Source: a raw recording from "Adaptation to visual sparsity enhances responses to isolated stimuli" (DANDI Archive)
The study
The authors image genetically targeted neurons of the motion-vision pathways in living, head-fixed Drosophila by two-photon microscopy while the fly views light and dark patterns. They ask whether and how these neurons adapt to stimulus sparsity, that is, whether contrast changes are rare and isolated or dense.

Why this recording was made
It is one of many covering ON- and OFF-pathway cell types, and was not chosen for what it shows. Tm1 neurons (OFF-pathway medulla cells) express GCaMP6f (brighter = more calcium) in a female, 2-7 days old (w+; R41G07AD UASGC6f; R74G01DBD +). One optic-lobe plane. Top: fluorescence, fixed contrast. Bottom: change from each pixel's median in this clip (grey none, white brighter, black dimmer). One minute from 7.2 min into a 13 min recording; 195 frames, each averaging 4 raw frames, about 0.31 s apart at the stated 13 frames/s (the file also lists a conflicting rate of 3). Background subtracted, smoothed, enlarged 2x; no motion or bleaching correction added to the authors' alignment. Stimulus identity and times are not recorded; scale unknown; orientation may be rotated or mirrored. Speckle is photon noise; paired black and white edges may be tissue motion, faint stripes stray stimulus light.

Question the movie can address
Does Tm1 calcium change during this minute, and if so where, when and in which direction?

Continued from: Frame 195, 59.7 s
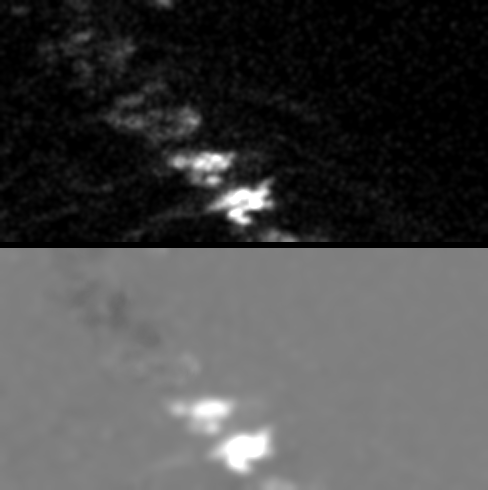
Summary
Tm1 neurons relay darkening from L2 toward T5, roughly one cell per column, so the labelled band samples neighbouring points in visual space. Over this minute its arbors gained and lost calcium repeatedly, in changing combinations. A staggered rise along the band (0.3-2.5 s) gave way to a shared decline (by 3.7 s), a brief second surge (4.3 s) and a low at 5.8-6.2 s. Single arbors and small groups then took turns. Nearly all columns were recruited at 26.8-27.1 s; activity passed from the pair through loop and ring to the intermediate cluster at 31.1-32.6 s; that cluster surged at 40.3 s; both ends peaked at 55.7 s; shared lows came near 16, 19.1, 41.8 and 56.3 s; and the two clusters responded together at 59.4-59.7 s. No one direction of travel recurred consistently. Probably local darkening excited L2 and opened Tm1 calcium channels. Drive could end because the scene brightened or because L2's response to darkening is itself transient in other work [PMC8967382]. The band's dimmest level was much the same at 5.8 and 56.3 s and large responses recurred to the end, so neither bleaching nor lasting fatigue dominated.

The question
Yes: Tm1 calcium changed in both directions, throughout the minute and along the band, most securely in the two clusters. The intermediate cluster peaked at 22.8 and 40.3 s, at about five times its low level; the farther cluster peaked at 26.8 and 59.7 s, at almost four times its own. Both did so within stable outlines. The band mixes local and shared activity: columns often responded separately, yet moments when all were low or all were raised were commoner than independent columns would give, although tissue movement may add to this. The ring region, the pair and especially the patch at the plane's margin are less certain because focus shifted. Without stimulus times, the movie cannot show what drove the changes or whether Tm1 adapts to sparsity.

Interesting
1. Neighbouring columns were partly coupled, not opposed. The two clusters sometimes differed (12.6 s, 40.3 s), but over the minute they rose together slightly more than chance (correlation about 0.3), and the loop and intermediate cluster more so (about 0.5). The farther cluster at 40.3 s was no lower than in a shared low, so its quiet needs no antagonistic surround. Confidence is moderate for the coupling, low for its cause: shared stimulus, overlapping receptive fields and mixed signal are all possible. Map each receptive field with noise, then darken one point with and without its neighbour.

2. Closely spaced responses hardly weakened: the farther cluster responded strongly at 26.8, 28.3 and 29.2 s, and the intermediate cluster's rise at 24.6 s was nearly 90% of that at 22.8 s. Summed residual calcium, GCaMP6f nonlinearity or stronger stimuli could hide adaptation. Confidence is moderate for the observation, low for the mechanism. Present identical paired dark flashes at varied intervals, and compare with voltage imaging.

3. Fine neurites followed the calcium of their own arbors. Those of the end patch, ring and farther cluster, and a fibre on the other side of the intermediate cluster, tracked their arbors closely (correlations about 0.7-0.8, after allowing for tissue shift). The farther cluster also had a matching fibre on its other side (about 0.6). Calcium therefore probably rises along the neurite, and at least these two clusters probably sit partway along it, as medulla arbors would, rather than at its end. The curved neurite near the intermediate cluster did not follow it (about 0.2). Confidence is moderate. Co-express a calcium-insensitive red marker and image fast volumes to separate calcium from focus and trace each process.

